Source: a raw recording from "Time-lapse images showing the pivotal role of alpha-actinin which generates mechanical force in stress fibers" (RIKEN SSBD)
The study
The authors use mouse C2C12 myoblasts expressing either an shRNA against all four isoforms of the actin crosslinker alpha-actinin or a non-targeting shRNA. The collection holds confocal time-lapse and FRAP recordings of stress fibers, and 4-hour migration movies on glass or soft (2.3 kPa) gel.

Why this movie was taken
It is one of several recordings in a single-cell migration assay comparing knockdown with control cells. These are knockdown cells, seeded sparsely on fibronectin-coated glass and grown overnight. Grey is phase contrast (37 C, 5% CO2), with no fluorescence, so alpha-actinin and actin are not seen directly. There is one panel: 25 frames, 10 min apart, 0 to 240 min; 0.441 µm per pixel, field 353 x 265 µm. No stimulus or drug is recorded. Each frame is one plane chosen for sharpness from seven, 2 µm apart; the chosen plane changes at frame 11 (100 min), so a step in focus or halo there comes from processing. Contrast is fixed, bright halos can clip, and drift is not corrected. Stationary blurred rings and whole-field brightness changes are probably instrumental (inferred).

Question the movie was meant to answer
How do myoblasts with reduced alpha-actinin move and change shape on glass over four hours, for comparison with control cells?

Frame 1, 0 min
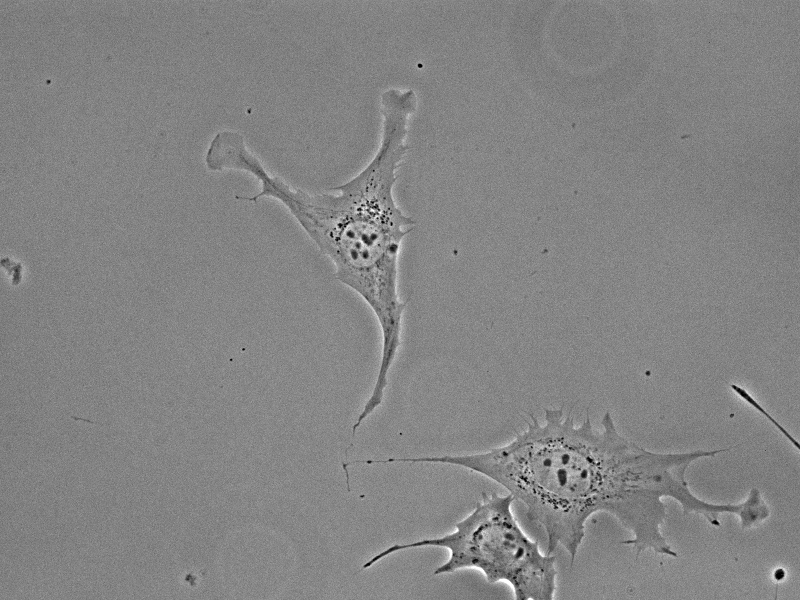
C2C12 myoblasts crawl as single cells on fibronectin, which their integrins grip. In such cells, actin polymerisation generally pushes out thin lamellipodia, new adhesions anchor them, and myosin II pulling on stress fibers drags the body forward and peels off the rear. Alpha-actinin crosslinks actin in stress fibers and helps couple filaments to adhesions, so depleting it could upset the balance between protrusion, grip and retraction. The movie probes that balance through shape and movement; the knockdown itself cannot be seen in phase contrast.

After a night on the substrate, these cells are spread and attached, but have several competing extensions. The upper cell holds its nucleus between three arms: two end in thin fans, probably lamellipodia, while the third tapers to a fine point like a tail. The larger neighbour is spread flat around a nucleus with prominent nucleoli, ringed by dark granules, probably vesicles, lysosomes or lipid droplets. Its scalloped, spiked margin suggests an edge under tension between adhesion points, and its long beaded process resembles a retraction fiber left by earlier movement. A third cell lies close against it. Clear polarity is not yet evident, and one frame cannot show which arms are advancing or whether this shape comes from the knockdown.

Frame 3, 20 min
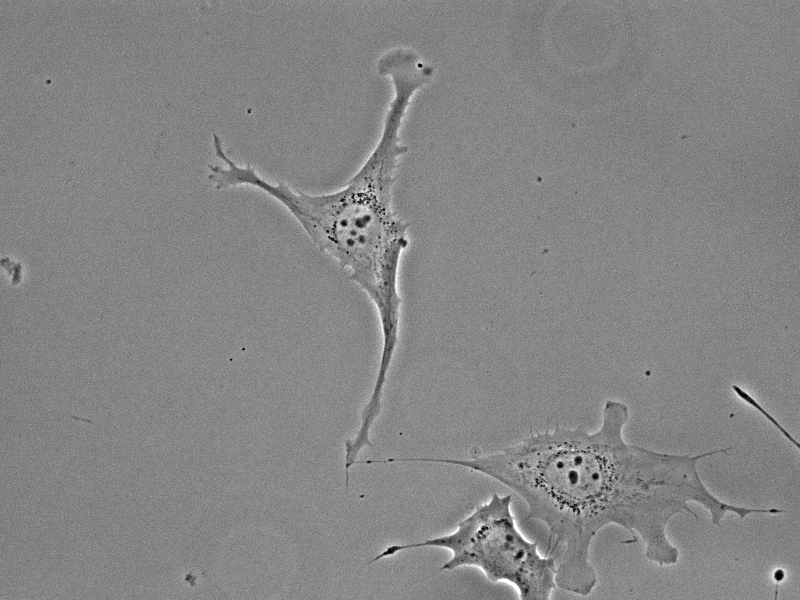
The cells are protruding at several sites at once, and some protrusions hold while others fail within ten minutes. The upper cell's fan opposite its pointed arm advances about 18 µm, roughly 0.9 µm/min, a rate that fits actin polymerisation pushing a lamellipodium. The cell's other fan folds by 10 min and is a ragged fork by 20 min, probably because its adhesions did not hold or its actin network was pulled back.

The pointed arm I likened to a tail is also protruding: it broadens into a blunt lobe, then extends to the neighbour's thin process, possibly guided by the fibers ahead of it. Pulled in opposing directions, the cell body shifts its nucleus only about 6 µm.

The large cell replaces spikes with broad, blunt lobes on both flanks, while a distal fan collapses to a thin strand within 10 min. Its nucleus moves about 5 µm toward that end, while its long process stays anchored. Whether this turnover reflects alpha-actinin loss needs the control cells.

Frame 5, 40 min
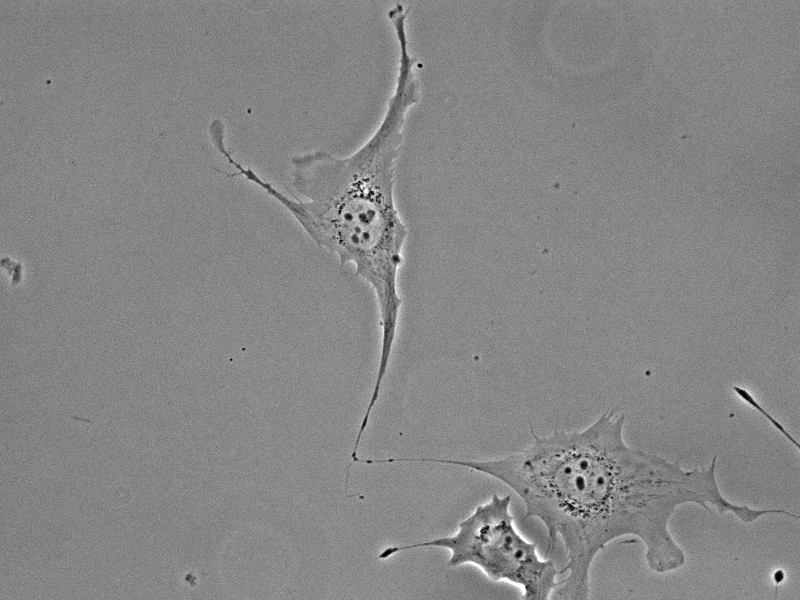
The upper cell now shifts its protrusive effort and begins to favour one side. A small lobe buds beside the nucleus, between the two upper arms, by 30 min and spreads into a thin sheet by 40 min. Its thickened rim suggests ruffling, so it may not be firmly anchored. A smaller lobe on the opposite flank lasts only one frame.

The longest arm advances about 13 µm by 30 min, then only about 6 µm as its fan collapses to a narrow tip. The contact arm loses its lobe and thins to a beaded strand, but its end stays joined to the neighbour's process, behaving as a tether under tension. The nucleus moves only about 4 µm, away from this tether.

In the large cell, one flank lobe shrinks to a spiked corner while a lower lobe narrows, then fans out again, as expected if protrusion and contraction alternate locally. Both cells remodel far more than they travel.

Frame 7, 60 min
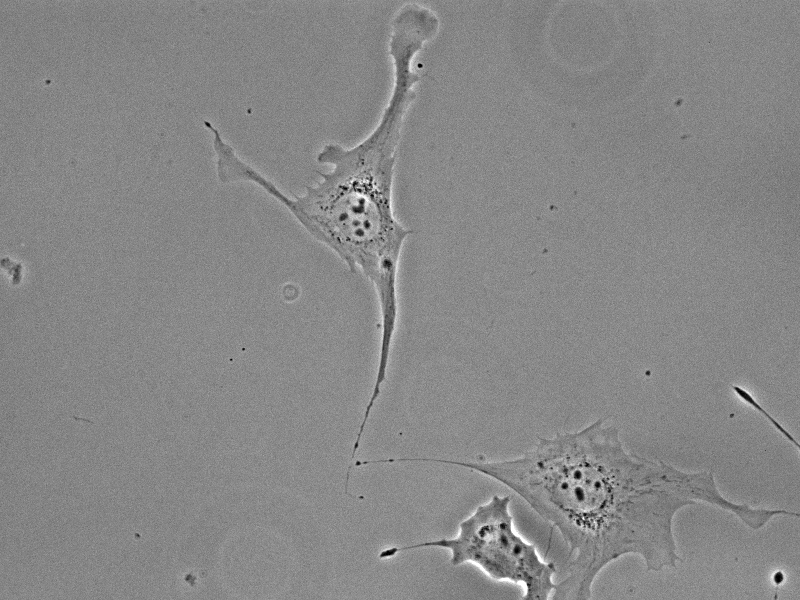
The upper cell keeps testing the same directions without committing to one. Its longest arm pulls back about 11 µm by 50 min while its narrow tip spreads into a two-lobed fan, then re-extends about 12 µm behind a single rounded fan. That recovers its earlier reach, with no net gain. The ruffling sheet between the arms is gone by 50 min, leaving a row of short spikes, probably retraction fibers; this supports weak anchorage. A smaller lobe follows at 60 min. The other upper arm spreads a sheet behind its tip, and the nucleus shifts only about 4 µm toward these arms.

The opposite tether seems to be loosening: its thicker strand now ends several µm short of the neighbour's process, though a finer thread could still link them.

The large cell loses its lobes facing the third cell and draws that margin into a smooth, probably taut line. Its lower paddle becomes a spiked corner as lamella fills in beside it, and its nucleus has already shifted about 5 µm toward that side, as far as the upper cell's. The third cell is slowly drawing in: its side process has thinned to a thread ending in a dark bead, and its halo has widened since the start, as expected of a cell growing thicker.

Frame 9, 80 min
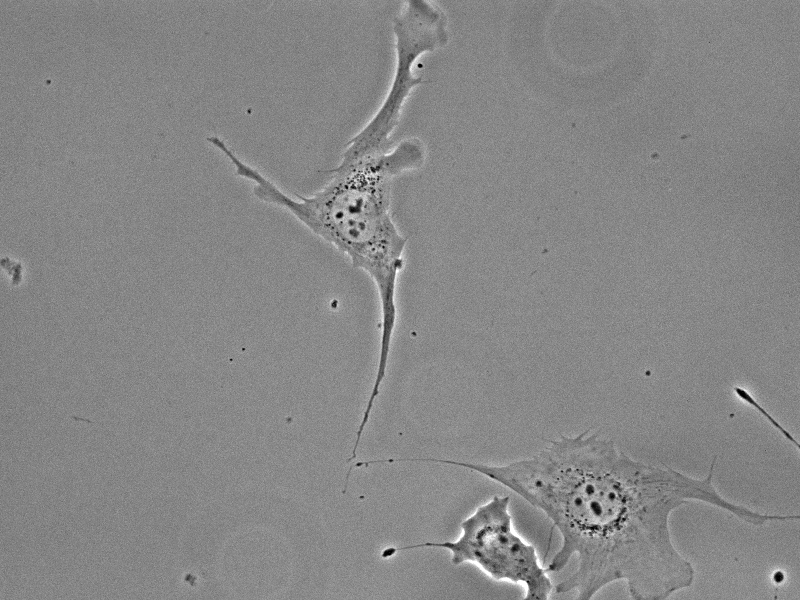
The large cell now couples protrusion to body movement more clearly, strengthening the smaller shift of its nucleus at 60 min. Its spiked lower corner becomes a broad, smooth lobe by 70 min, and the nucleus then follows, covering about 7 of its 9 µm shift in the last ten minutes. The opposite margin draws in to a row of spikes, probably retraction fibers, while the distal fan narrows. Myosin II contraction against new adhesions in the lobe would explain this, but forces are not visible. Its long process stays anchored.

The upper cell keeps redistributing its protrusions. One upper arm spreads a fan and gains about 8 µm, then loses about 15 µm as the fan collapses. The lobe between the arms is gone by 70 min, and a spike on the opposite flank swells into a rounded lobe, advancing about 13 µm by 80 min. The longest arm leaves the field. The nucleus shifts only about 2 µm.

The tether again reaches close to the neighbour's process, so my suggestion that it was loosening is weakened.

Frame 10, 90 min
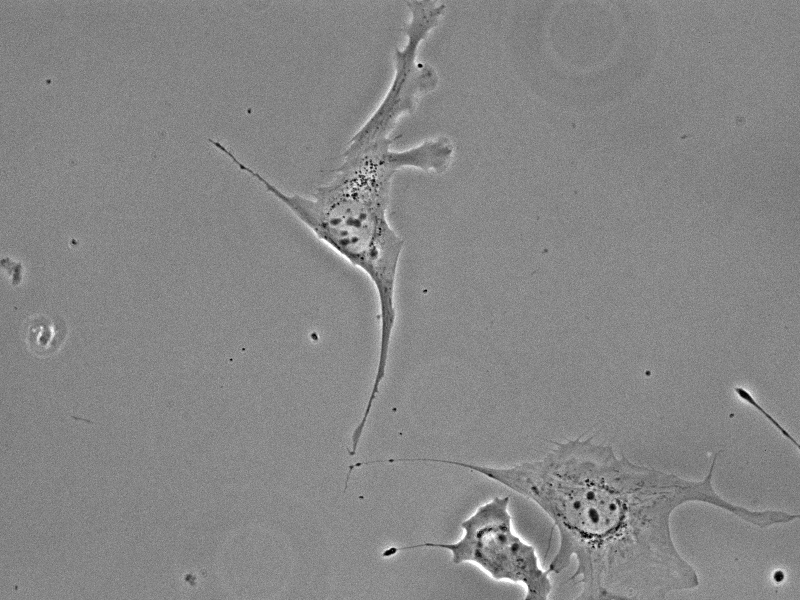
[90 min] The upper cell is becoming more polarised, with protrusion concentrated on one side and thinning on the other. Its flank lobe advances another 13 µm, roughly 1.3 µm/min, as its base narrows into a stalk behind a ruffled fan. A second lobe forms on the same side of the longest arm, whose distal fan grows ragged. The other upper arm thins to a beaded strand while its tip stays anchored, as a stretched, retracting extension would. The margin linking it to the tether loses its spikes and becomes a smooth arc, probably under contractile tension.

The nucleus shifts about 5 µm toward that arc, opposite the new lobes, while most granules stay put. Internal forces therefore appear to be repositioning it rather than the whole body advancing. The tether ends bluntly, with no visible thread to the neighbour's process.

In the large cell, lamella fills the gaps beside the lower lobe and the nucleus follows by about 3 µm, supporting the earlier coupling. Its distal fan partly re-spreads.

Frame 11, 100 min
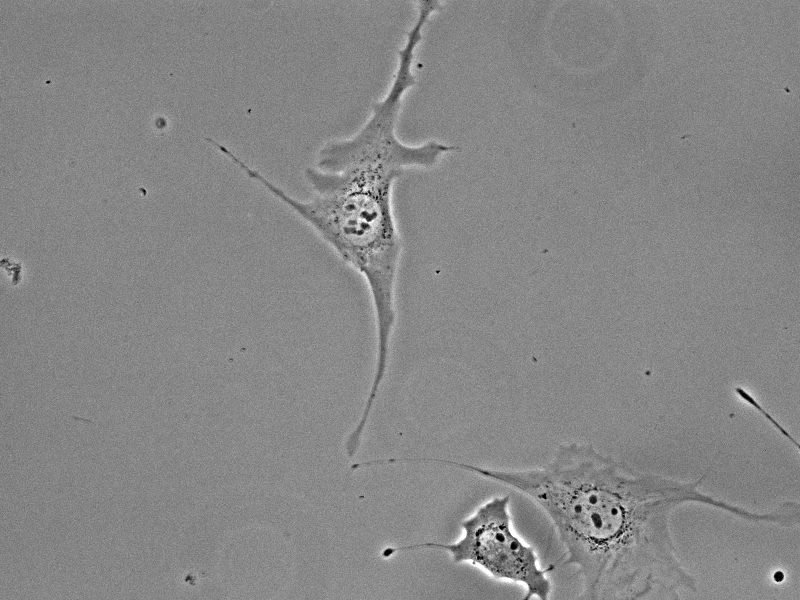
The upper cell switches its protrusion to the opposite side, so my reading at 90 min that it was becoming polarised now looks premature. Its stalked flank lobe loses its ruffled fan and shrinks to a narrow tip with a fine thread, while the second lobe disappears and the longest arm thins to a strand. At the same time, two broad lobes push about 10 µm from the previously spiked margin between the upper arms, roughly 1 µm/min. Loss of adhesion at the old lobes probably freed actin and membrane for new ones, though local signalling could also have switched.

The nucleus moves about 5–6 µm back from the smooth arc, largely undoing its last shift, and granules now line its far side. The cell's contents are thus moved to and fro between anchored arms, with little net travel.

The large cell's nucleus creeps about 2–3 µm farther toward its lower lobe; apparent loss of marginal spikes may reflect the focal-plane change.

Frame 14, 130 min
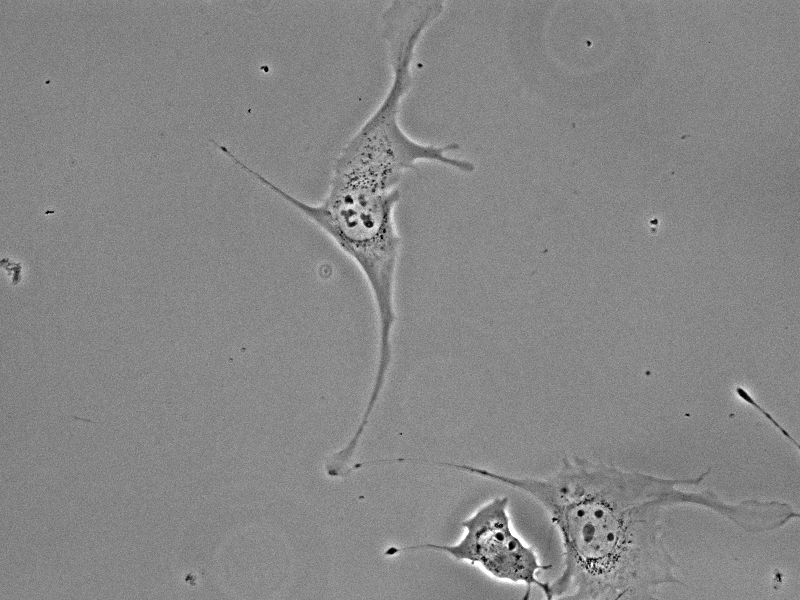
The upper cell quickly reverses the switch I described at 100 min. The lobes between its upper arms shrink to spikes by 110 min and are gone by 130 min, while the narrowed arm opposite re-spreads into a broad fan, frays by 120 min and collapses to a fork. Protrusion also moves to the longest arm, which forms a wide fan, and to the contact arm. There a small bulge appears successively farther along until the end broadens against the neighbour's process, possibly one travelling actin wave. That end advances about 12 µm. The nucleus jumps about 11 µm toward the base of the fan and the longest arm, then drifts almost entirely back, so forces shuttle it without body travel.

The large cell's nucleus moves about 6–7 µm farther, mostly by 110 min, and its nucleoli show it turning roughly 35° by 130 min, reversing a smaller opposite turn made up to 80 min. Dynein-microtubule pulling or uneven actomyosin drag could supply the torque. Its distal fan collapses and re-forms. The third cell gathers its lower corner into a thick, dark foot held by thin strands, as expected of a cell pulling in against its last adhesions.

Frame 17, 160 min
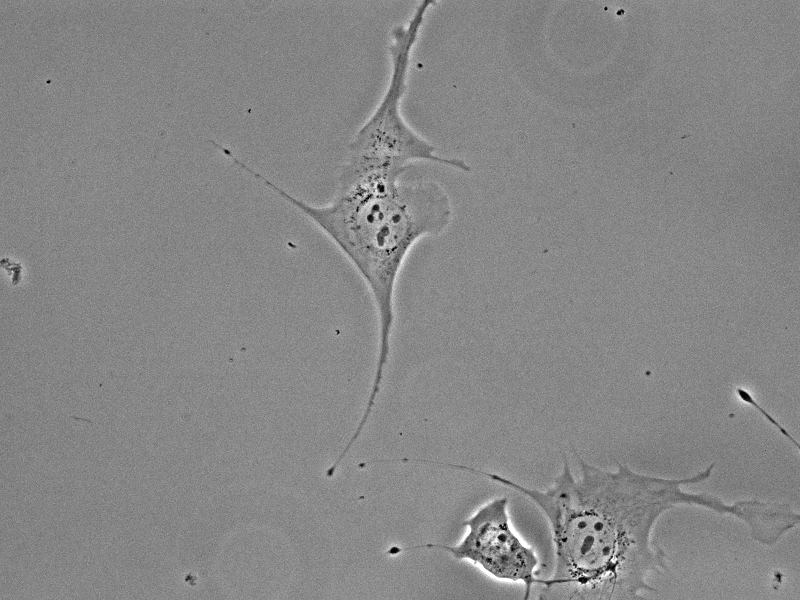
The upper cell shifts its protrusion again, this time to the flank beside its nucleus. A short finger there becomes a broad, thin sheet by 150 min, advancing about 14 µm, then about 8 µm more by 160 min, fitting a fast actin-driven lamellipodium. The nucleus follows by about 11 µm, fastest as the sheet opens, and its edge grows fainter, perhaps because the cell flattens. Elsewhere the longest arm's fan is already lost by 140 min, and the forked arm thins to one tip.

The contact arm loses its end lobe by 140 min and returns to a beaded strand, its tip nearly fixed but about 14 µm short of the neighbour's process. It is therefore probably anchored to the glass, so my earlier reading of a tether held by the neighbour was probably wrong.

The large cell withdraws lamella from its outer flank into a smooth, probably tensed arc, while its nucleus creeps about 5 µm. From 140 min a dark, branched process links the third cell's corner to its perinuclear region; its owner is unclear.

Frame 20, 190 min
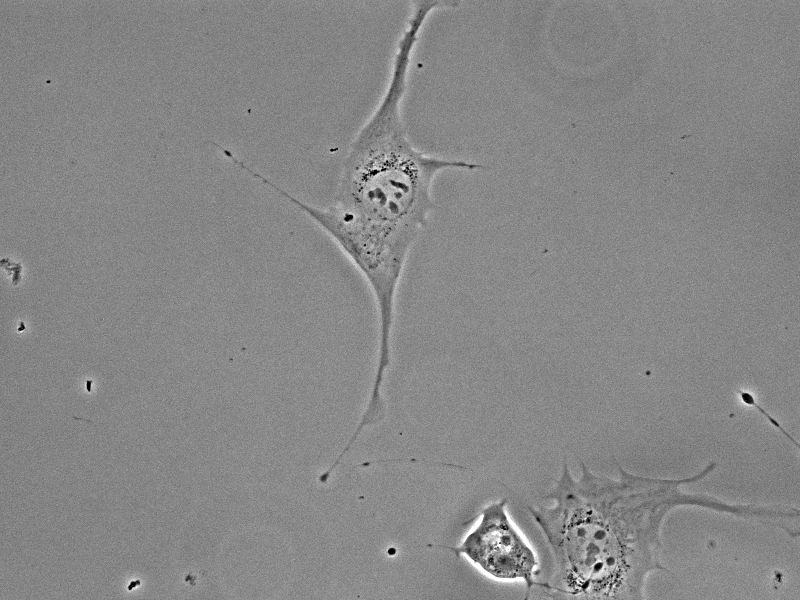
The large cell is releasing its old tail. Its long process thins by 170 min, its thicker base draws back toward the body by 180 min, and by 190 min a thin beaded thread remains on the glass beyond a gap. This supports the retraction-fiber reading, although the process no longer anchors the cell as it did before. Contraction probably overcame its strength. The nucleus moves only about 3–4 µm, so release has not yet produced rapid travel, and the distal fan has collapsed.

The upper cell loses its flank sheet by 170 min, leaving spikes; a replacement lobe at 180 min also fails within ten minutes. Its nucleus reverses about 12 µm toward the longest arm, and its nucleoli suggest a turn of roughly 60–90°, while granules gather ahead of it. Microtubule motors or uneven actomyosin forces could do both. The contact arm's end stays anchored as a small lobe forms farther back.

The dark branched process now crosses the large cell's nucleus, so it probably lies over that cell.

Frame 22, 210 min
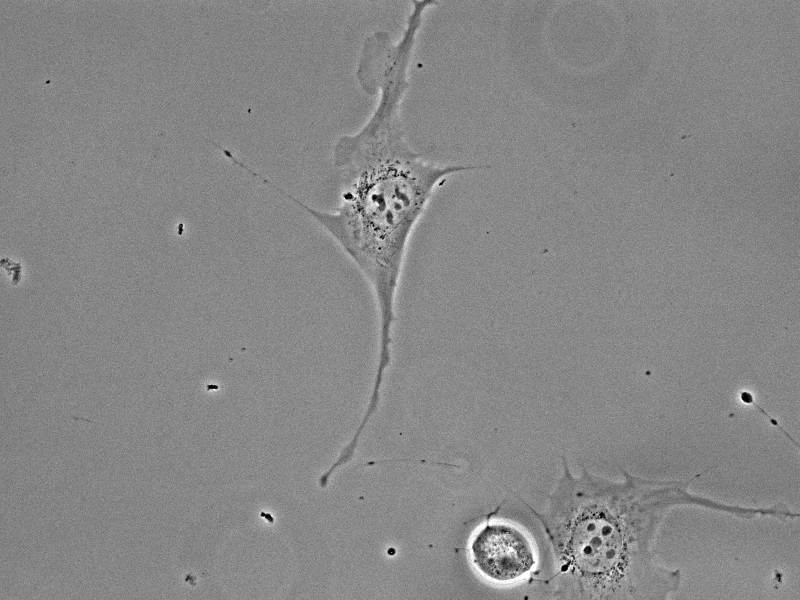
The third cell, which has been slowly drawing in its margin and thickening, now pulls free of its corners and rounds up. Its flank is already smoothing at 200 min, and by 210 min the cell is a ball with a bright halo, while thin fibers still mark its former corners. Mitotic rounding, driven by adhesion disassembly, cortical myosin and osmotic swelling, is plausible. However, no condensed chromosomes are discernible, and so gradual a retraction fits detachment or early death at least as well. The dark branched process draws back from the large cell's nucleus toward it, suggesting it belongs to this cell, but a dark bead stays over that nucleus, so a fragment was probably shed.

The upper cell's longest arm ruffles by 200 min, then spreads thin sheets along one side by 210 min, but its nucleus moves about 5 µm the other way. On the contact arm, a bulge travels roughly 20 µm toward the anchored tip, about 1 µm/min, and is still some 16 µm short of it; this supports an actin wave.

The large cell thins its distal arms and puts out a new flank lobe; its nucleus shifts about 4 µm away from the rounding cell. Dark rods 4–7 µm long, some segmented, drift through the medium; they resemble bacteria, so contamination may be stressing the cells.

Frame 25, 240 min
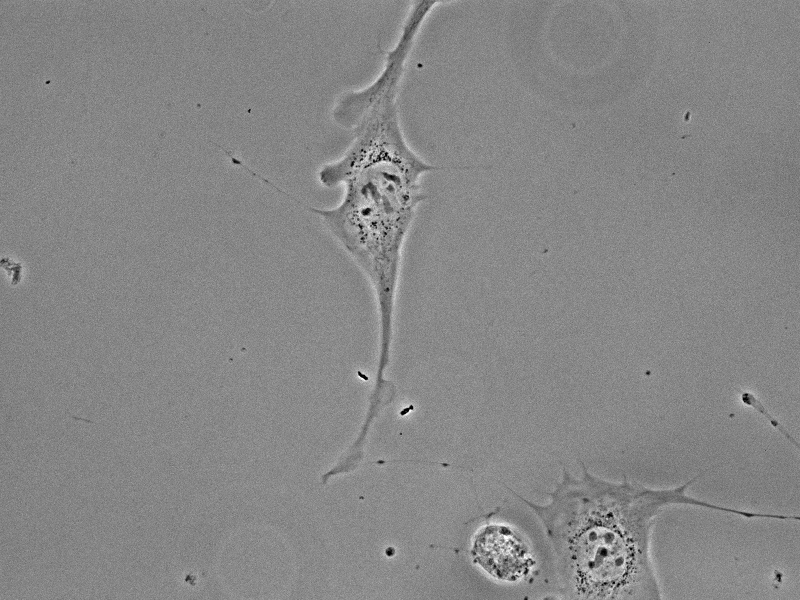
The third cell is probably dying, so the mitotic rounding I considered plausible at 210 min now looks unlikely. By 220 min its halo has largely collapsed without the body re-spreading, leaving a coarsely granular remnant that neither moves nor divides through 240 min. Membrane rupture and leakage of cytosol would lower its optical density this way, though without a viability dye that is a guess, and one death cannot be blamed on the knockdown.

The upper cell's arm sheets fold into a narrow ruffle by 220 min, then two new lobes bud on the same flank and thicken. The arm that thinned to a beaded strand at 90 min separates from that strand by 240 min, while the once-forked arm opposite shrinks to a thread. On the contact arm, the end narrows to a fine thread at 230 min and then broadens again at 240 min as another bulge reaches it, with a further one following. This strengthens the actin-wave reading and suggests that each bulge renews the tip.

The large cell loses its flank lobe, leaving a smooth, probably tensed arc; its nucleus drifts about 4 µm. Beads on its broken tail thread slide toward the cell, so the thread is probably still recoiling. The upper cell finishes still remodelling more than travelling, whereas the large cell has carried its nucleus about 40 µm; attributing either to alpha-actinin loss requires controls.

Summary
Sparse myoblasts crawl when actin-driven protrusions outlast their rivals and contraction brings nucleus and rear along. Here the upper cell rarely resolves that competition. Its fans advance at about 1 µm/min, but most collapse within 10–20 min and new ones arise elsewhere (flank at 80–90 min, opposite side at 100 min, nuclear flank at 150–160 min). Its nucleus shuttles between long-lived arms and ends only about 25 µm away.

The larger cell is more persistent. Its nucleus starts toward the lower side by 60 min, its lower lobe broadens at 70 min, the nucleus follows faster at 80 min, and the old tail thins and breaks to a beaded thread by 190 min. Its nucleus ends about 40 µm away, supporting linked protrusion, contraction and rear release, although forces and adhesions are unseen, the lobe's outer flank withdraws by 160 min, and the field cuts off part of its front.

The third cell draws in gradually from the start, rounds by 210 min and becomes a granular, motionless remnant from 220 min, probably dead. Segmented rods 4–7 µm long, probably bacteria, drift through the medium late on (clear by 190 min); no link to this death is shown.

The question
The movie answers partly. It describes knockdown cells but cannot show what the knockdown changes. The two living cells remain spread, protrude rapidly and move slowly: nuclear net displacement is about 25 and 40 µm in 240 min, or 0.1–0.17 µm/min. The upper cell repeatedly reverses and keeps elongated arms; the larger cell mostly holds one direction, apart from a 4 µm reversal at 200–210 min. Crosslinkers help stress fibers pass myosin force to adhesions (PMC11347286), so reduced crosslinking could weaken adhesion or directional commitment. Two sister knockdown movies show similar many-armed cells with competing fans and net nuclear shifts of about 36 and 14 µm. Two control movies give little contrast: one cell with long-lived arms shifted about 12 µm and may have been entering mitosis, and two others rounded and apparently died, so neither long arms nor death is specific to the knockdown. These few cells, arms leaving the field and no measured alpha-actinin level preclude a verdict.

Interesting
1. Bulges travel along the upper cell's contact arm toward its anchored tip (110–130, 190–210 and 220–240 min), about 1 µm/min, and the tip re-broadens as two of them arrive. They may be actin waves renewing that tip; in young neurons such waves run from cell body to tip at 2–3 µm/min and trigger growth spurts (PMC4805541). Moderately sure of the movement, less of the cause; membrane or cytoplasm flow could also do it. Test with LifeAct imaging every 30 s and Arp2/3 inhibition.

2. Nuclei turn as they shift: the large cell's turns about 25° one way by 80 min and about 50° back by 160 min, and the upper cell's turns roughly 80–90° (160–190 min). This could reflect unbalanced microtubule or actomyosin pulling; nuclear shuttling depends on dynein in one glioma line and on actomyosin in another (PMC3972233). Fairly sure for the large cell; nucleoli can rearrange. Test with labelled chromatin, dynein inhibition and LINC-complex disruption.

3. Withdrawn arms leave threads bearing dark beads about 2 µm wide (190–240 min). These could be migrasomes, 0.5–3 µm vesicles on the tips or branch points of retraction fibers (PMC9786993). However, beads on the large cell's tail slide about 6 and 14 µm toward the cell in 50 min, which favours pearling of a recoiling membrane thread. Sure of the beads and their sliding, unsure of identity. Test with tetraspanin-4 labelling and electron microscopy.

